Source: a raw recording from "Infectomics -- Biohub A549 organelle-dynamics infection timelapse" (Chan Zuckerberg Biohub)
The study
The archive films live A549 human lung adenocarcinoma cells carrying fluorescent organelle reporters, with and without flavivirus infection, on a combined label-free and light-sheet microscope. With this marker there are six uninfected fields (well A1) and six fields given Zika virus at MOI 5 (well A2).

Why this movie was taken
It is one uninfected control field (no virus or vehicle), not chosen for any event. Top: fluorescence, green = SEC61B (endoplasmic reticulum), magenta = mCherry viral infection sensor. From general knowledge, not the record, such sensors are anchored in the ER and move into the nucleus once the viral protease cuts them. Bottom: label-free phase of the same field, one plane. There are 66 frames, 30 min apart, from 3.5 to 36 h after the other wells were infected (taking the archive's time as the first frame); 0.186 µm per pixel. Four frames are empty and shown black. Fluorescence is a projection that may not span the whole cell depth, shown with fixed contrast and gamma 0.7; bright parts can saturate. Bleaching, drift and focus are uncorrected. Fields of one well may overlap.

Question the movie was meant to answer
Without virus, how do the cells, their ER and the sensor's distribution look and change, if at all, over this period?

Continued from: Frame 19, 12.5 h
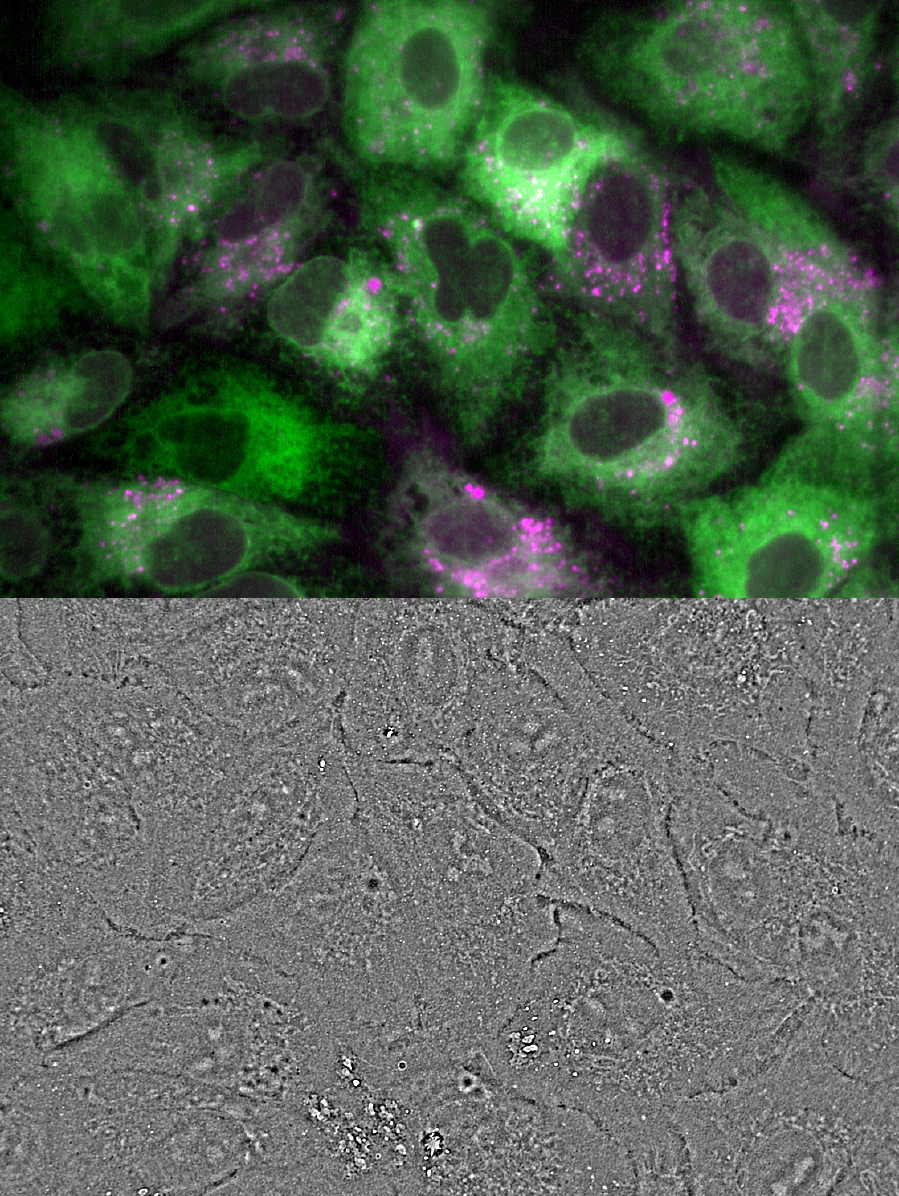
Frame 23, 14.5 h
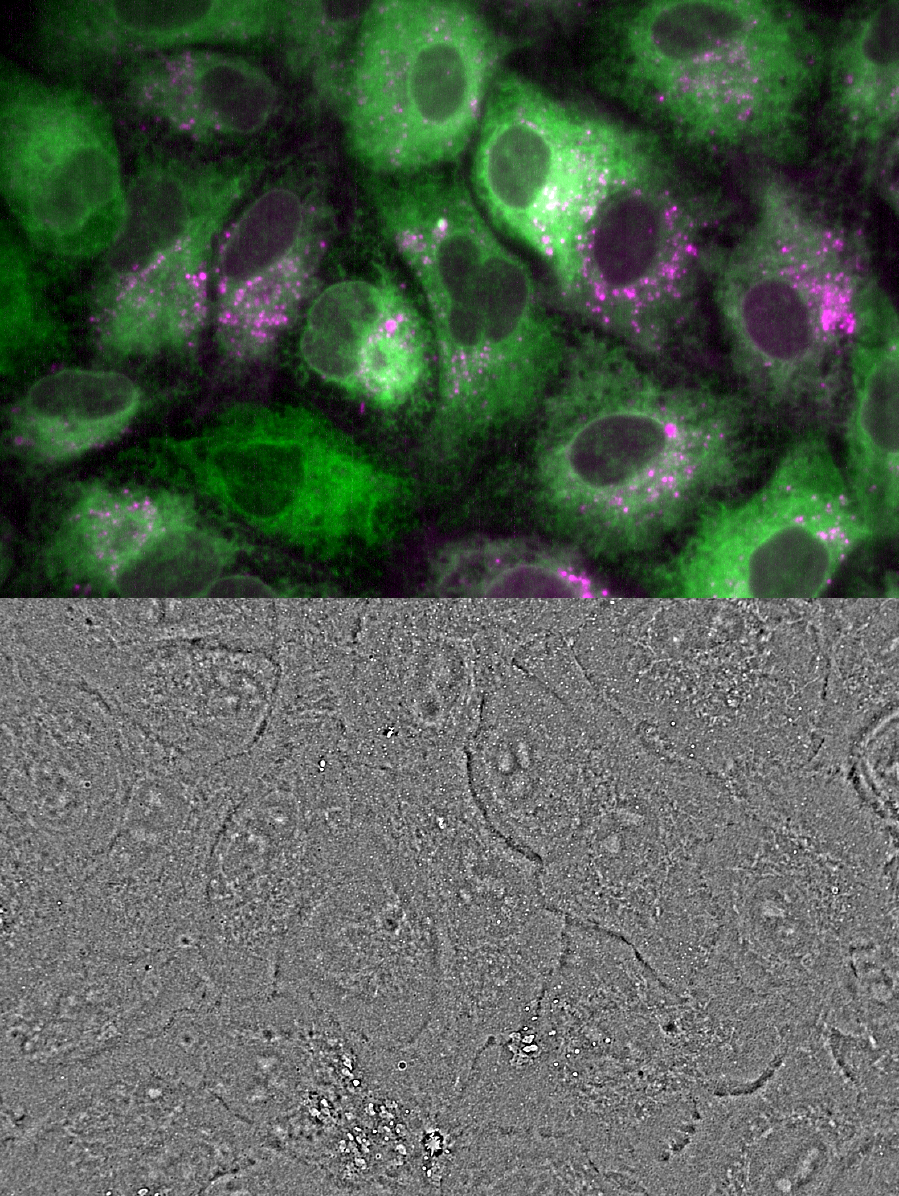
The sheet keeps migrating, with no mitosis completed in view, and neighbours move independently. The brightly SEC61B-positive, sensor-poor cell at lower left crawls toward the vacated space below centre. Its nucleus travels about 10 µm behind an advancing ER-rich front, while the sensor-rich cell formerly there continues out of view. At right, the SEC61B-rich cell moves toward the edge and its sensor-rich neighbour follows more slowly, its puncta gathering into a tighter cluster ahead of the nucleus, probably by microtubule transport. The cell from the top stops wedging forward and keeps a long, smooth border against the lobed-nucleus cell.

The compact daughter's large sensor body fades at 14.0 h, then a smaller body reappears deeper in the ER heap with a dark phase spot. This again fits movement through focus. The heap encircles an ER-poor centre, perhaps the centrosome–Golgi region or a vacuole. Nuclear sensor still shows no general rise.

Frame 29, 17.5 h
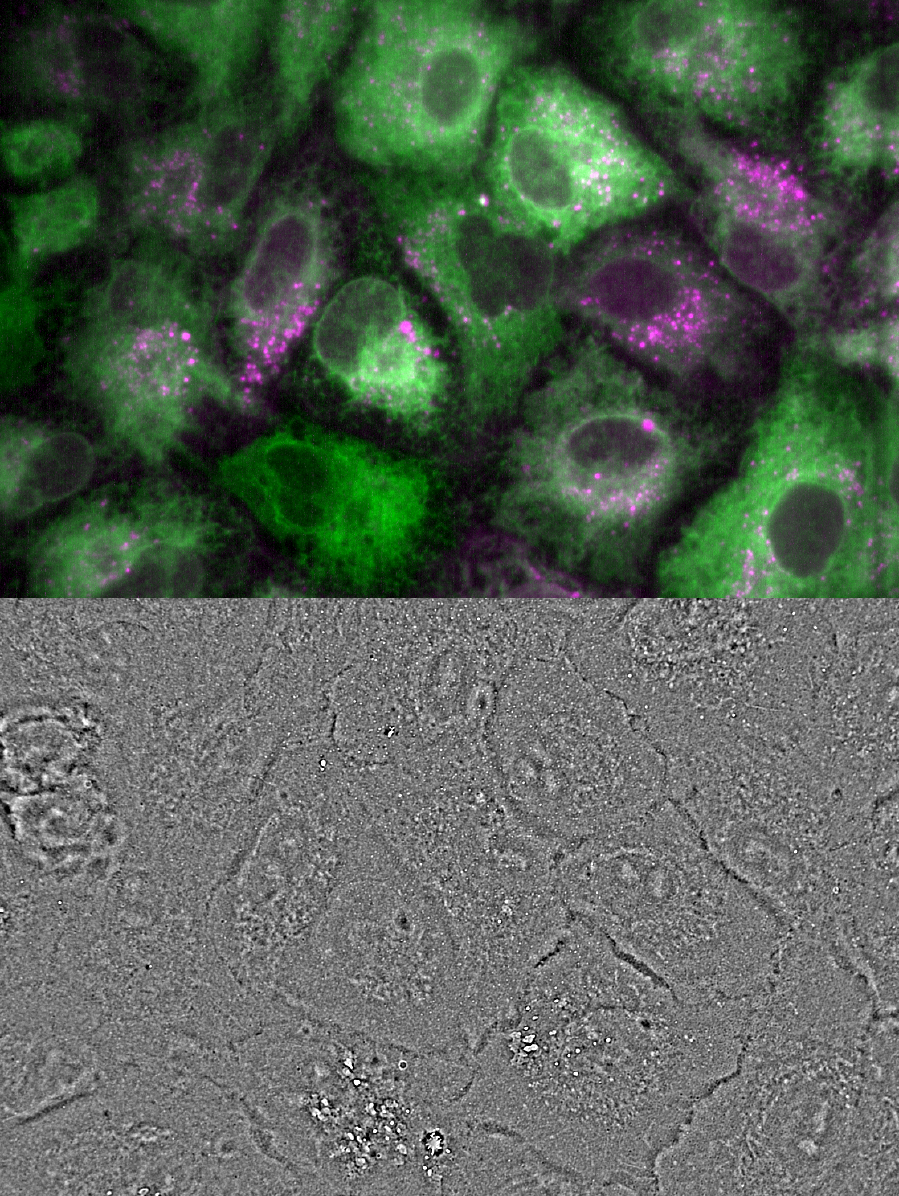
The uninfected cells keep dividing and repolarising. The SEC61B-positive, sensor-poor cell at the left edge is still flat at 16.5 h, rounds up with a thick phase border by 17.0 h, and by 17.5 h is two compact, blebbing bodies. Anaphase and furrowing probably again fit within one 30 min gap, and the blebs suggest uneven cortical tension in late cytokinesis.

In the two sensor-rich cells, puncta reorganise with movement. The right-hand cell swings its cluster from beside the nucleus to its upper side, mostly by 16.0 h, then narrows in that direction, so it has turned rather than continued toward the edge. Its partner gathers scattered puncta below the nucleus while spreading into the gap. Microtubule reorientation, perhaps with centrosome repositioning, could explain both. The cell from the top withdraws its wedge and extends sideways, its dense ER spreading out.

Sensor now rises across the cells, by about a fifth between 14.5 and 17.5 h, while SEC61B stays nearly level. Followed nuclei gain a similar small fraction, so the cells probably hold more sensor overall, without selective transfer into nuclei.

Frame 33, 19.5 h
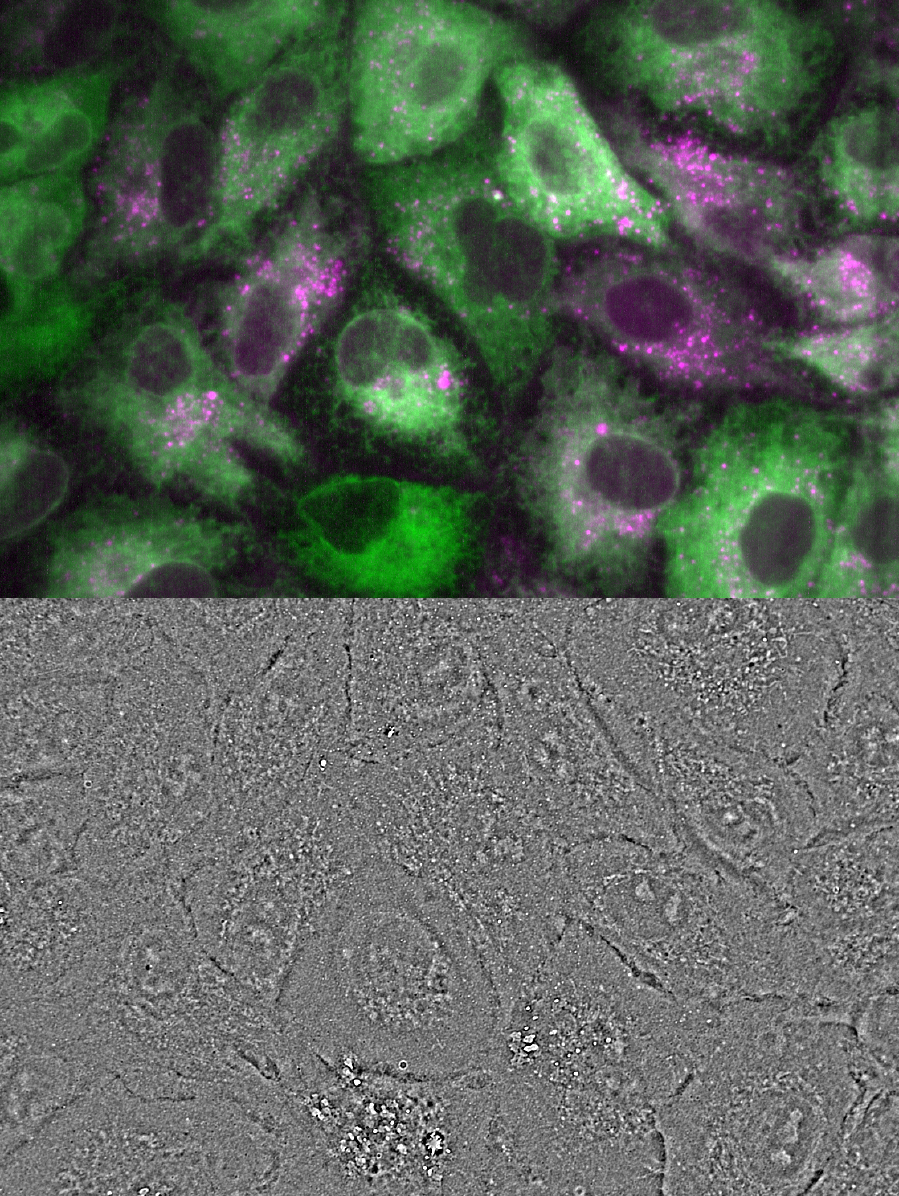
The left-edge daughters have finished rounding down from mitosis. They lose their blebs and thick phase borders by 18.0 h, then spread more slowly, and by 19.5 h SEC61B outlines irregular nuclei, so flattening is fast and nuclear reshaping takes longer.

The elongated sensor-rich cell left of centre reverses its internal layout: its puncta pass from the lower end of the nucleus to its flank by 18.5 h and to its upper side by 19.5 h, while the nucleus shifts about 11 µm the other way. Probably the microtubule array and centrosome repositioned, with opposing forces on the nucleus.

The sensor-poor, brightly SEC61B-positive cell keeps migrating, withdrawing its rear point as its nucleus follows the ER-rich front by about 9 µm. The compact daughter's nucleus becomes indented beside its ER heap, perhaps from local pressure. A cell from the top wedges in between neighbours.

Sensor keeps rising across the cells, by nearly a fifth, with nuclei gaining less than a tenth, so most of the gain is outside nuclei. Both channels, and the cell-free background, step up together at 18.5 h, so part of the brightening comes from imaging.

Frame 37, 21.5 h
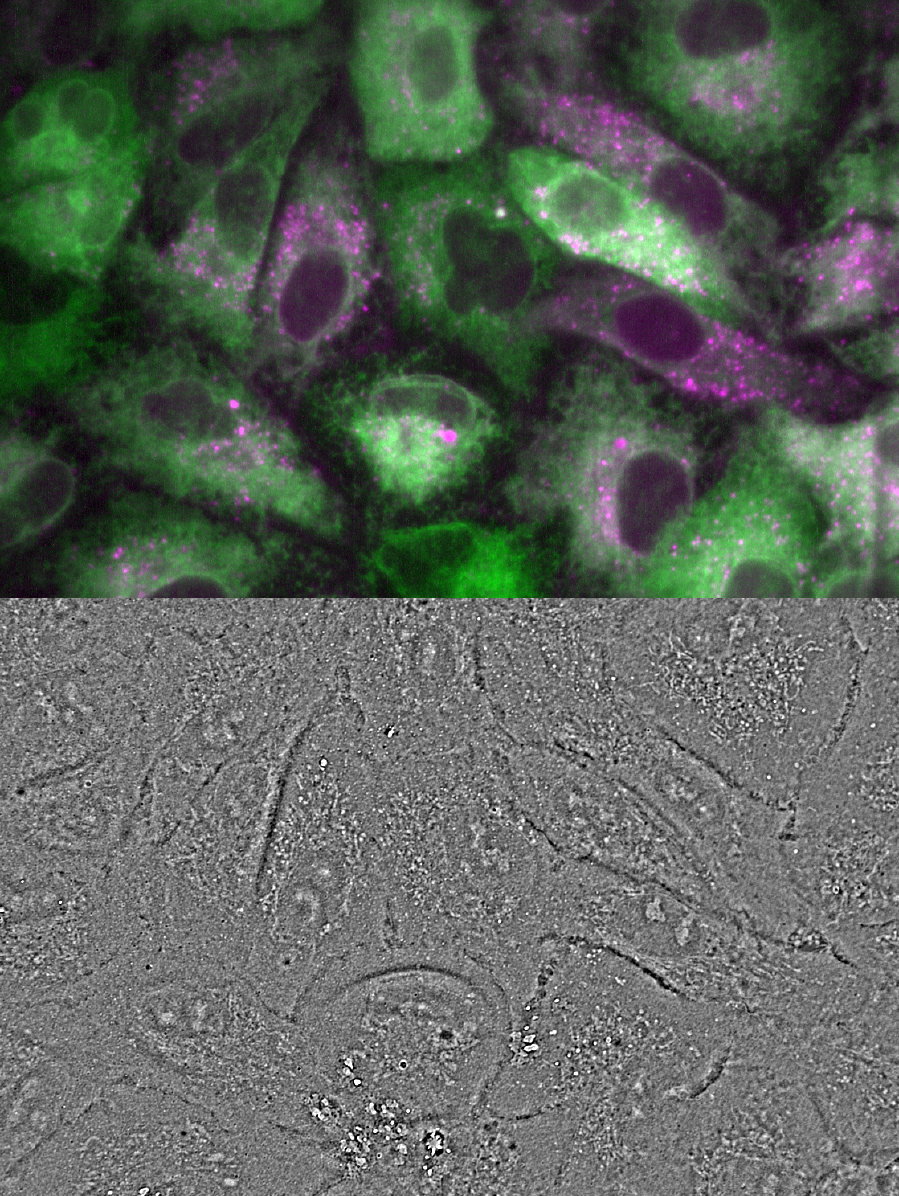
The cells keep migrating, with no new mitosis, and internal forces are visibly reshaping nuclei. The SEC61B-bright cell wedging in from the top advances between the lobed-nucleus cell and the upper sensor-rich cell. Its front and nucleus move steadily, but its tethered rear releases abruptly between 20.5 and 21.0 h and rounds up, probably as old adhesions detach under myosin tension.

The compact daughter's nucleus flattens into a crescent against the upper margin, capped by a curved phase ridge, as the ER heap occupies the space below. This supports local pressure as the cause of its earlier indentation. Near lower right, another nucleus turns from roughly horizontal to upright, mostly by 20.5 h, beside a shifting neighbour.

Left of centre, the sensor-rich cell's nucleus now follows its puncta upward, consistent with completed repolarisation. In the left-edge daughters of the 17.5 h division, SEC61B still outlines lobed nuclei, so irregularity persists about four hours after division. Nuclear sensor remains cell-specific; sharper signals in two migrating cells reflect thinner SEC61B haze over their nuclei rather than more nuclear sensor.

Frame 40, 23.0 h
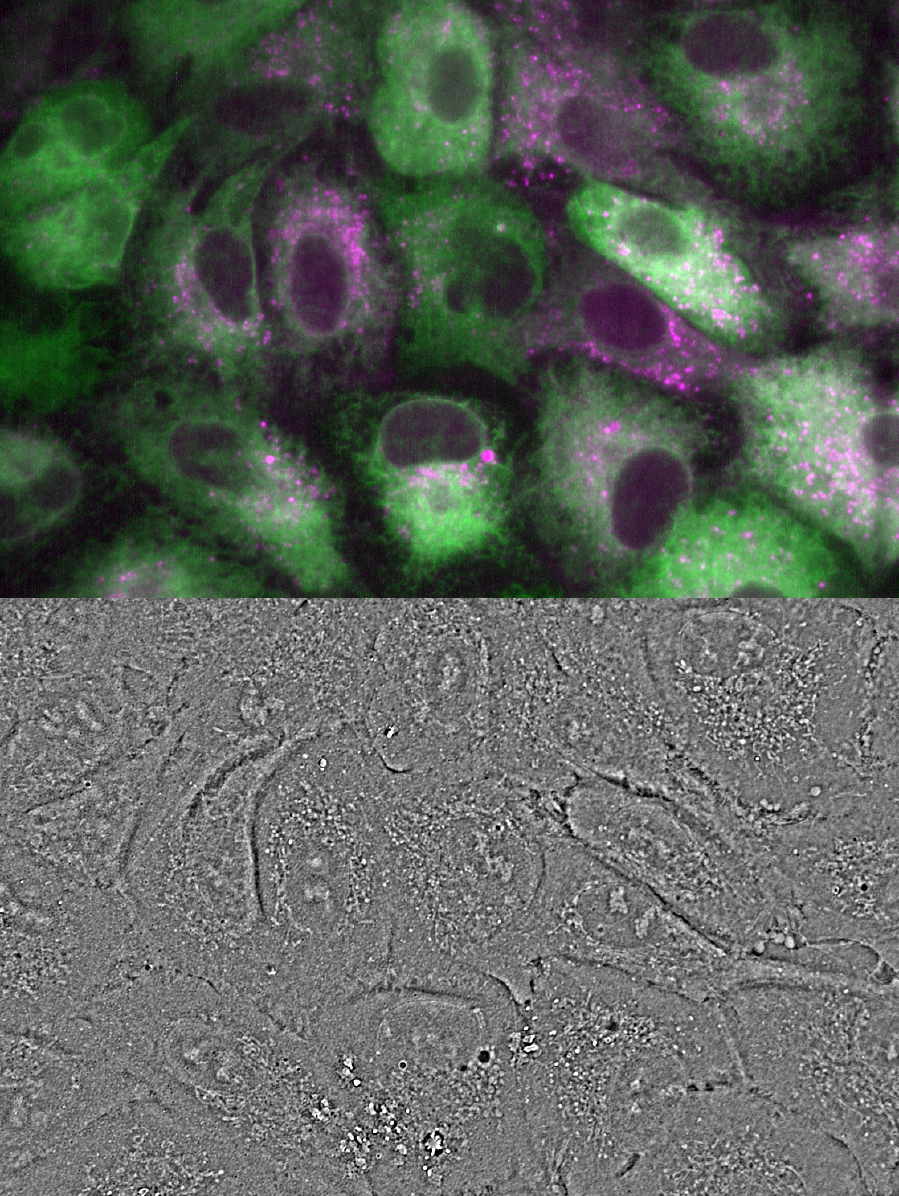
The cells keep migrating without a visible mitosis, and several change direction. The upper sensor-rich cell repolarises away from its SEC61B-rich neighbour: its nucleus travels about 18 µm back toward the puncta-bearing side, mostly between 22.0 and 22.5 h. The neighbour continues the opposite way, drawing in its rear as its nucleus advances about 10 µm. The lower sensor-rich cell shortens as its long right-hand extension withdraws or thins, gathering puncta close to the nucleus. Left of centre, a nucleus slides about 11 µm downward toward its own puncta, probably pulled through microtubule or actomyosin forces.

The compact daughter's crescent nucleus re-expands to a bean shape, while its underside remains flattened against the ER heap. Since the heap persists, its pressure alone does not explain the crescent; changing load from the cell margin probably contributed. The large sensor body and its dark phase counterpart shift to the nucleus's flank.

Nuclear sensor shows no general rise.

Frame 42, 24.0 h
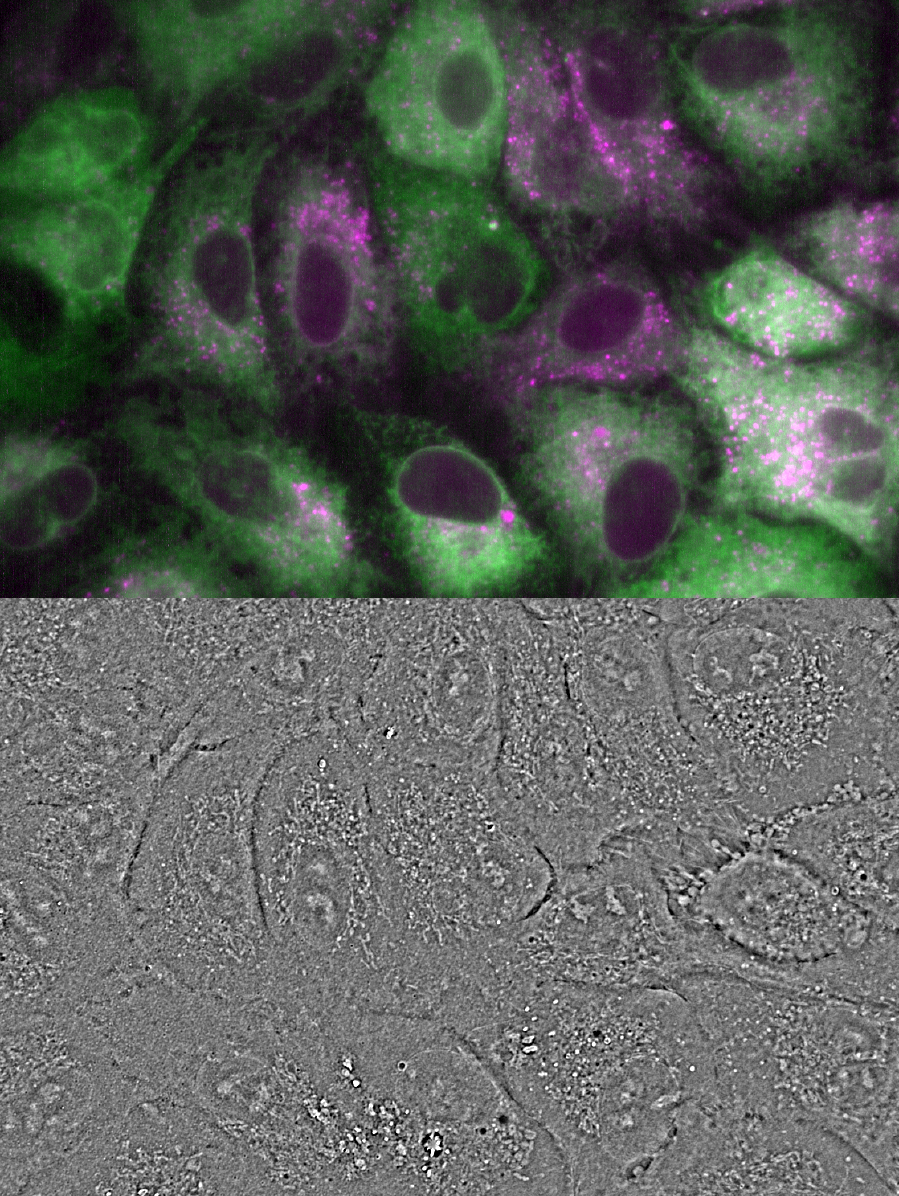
The SEC61B-rich cell is detaching and compacting beside its right-hand neighbours. Its rear moves about 10 µm by 23.5 h, then about 17 µm in the next half hour, as the cell shortens from roughly 37 to 24 µm. By 24.0 h it has a thick phase border with radial fibres trailing from its rear, probably retraction fibres, and no clear nuclear outline. Early mitosis is plausible, but contraction after rear release, with ER covering the nucleus, could look the same.

The compact daughter's nucleus fills out into an oval and sinks about 8 µm toward its ER heap, the sensor body staying at its flank. This supports changing load, not fixed heap pressure, as the cause of the crescent. Left of centre, sensor puncta tighten above a nearly stationary nucleus.

A sensor-rich cell enters from the top, puncta lining its contact edge. The right-edge cell reveals two nuclear profiles divided by a SEC61B seam: a binucleate cell or cleft nucleus, with no division seen. Nuclear sensor shows no clear general rise.

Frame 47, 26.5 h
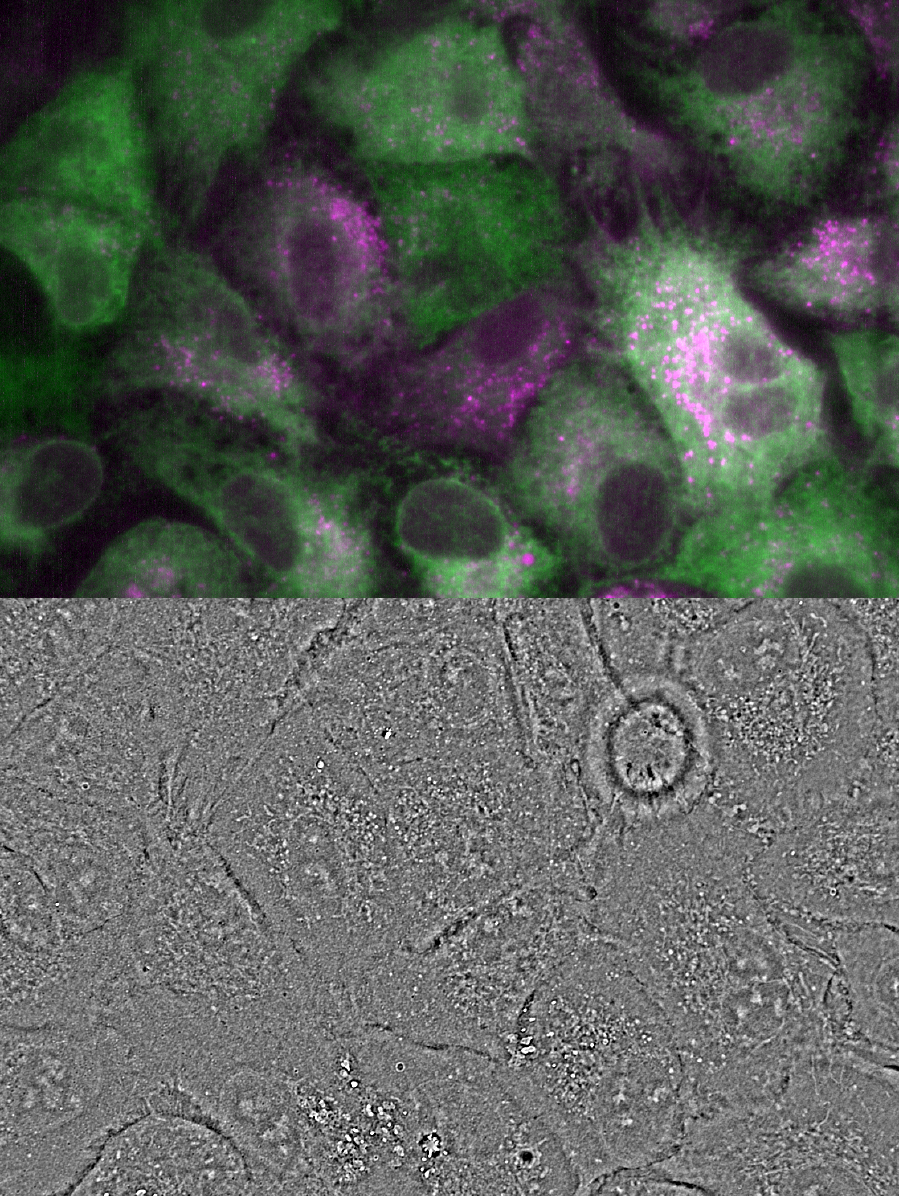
The sensor-rich cell that entered from the top is probably entering mitosis, while the upper sensor-rich cell beside it stays flat. After the entering cell's nucleus advances about 15 µm behind its puncta by 25.0 h, the cell compacts by 26.0 h, sensor puncta ring a dark centre, and by 26.5 h it is a phase-thick sphere. Fine fibres remain below it, probably retraction fibres. The sphere itself is nearly dark in fluorescence, most likely because it has risen above the imaged depth; division is not yet visible, so rounding during detachment or death remains possible.

The compacted SEC61B-rich cell instead regains a nuclear outline by 25.0 h and slides out of view, favouring contraction after rear release over mitosis. Into the vacated space, the cell with paired nuclear profiles migrates about 23 µm, nearly all of it after 24.5 h, its puncta leading. The profiles travel together with the SEC61B seam intact, favouring true binucleation.

Nuclear sensor looks weaker in several cells, but its level in followed nuclei is nearly unchanged. Fluorescence is fully out of focus at 25.5 h and returns with more SEC61B haze over nuclei, so the weakening is optical.

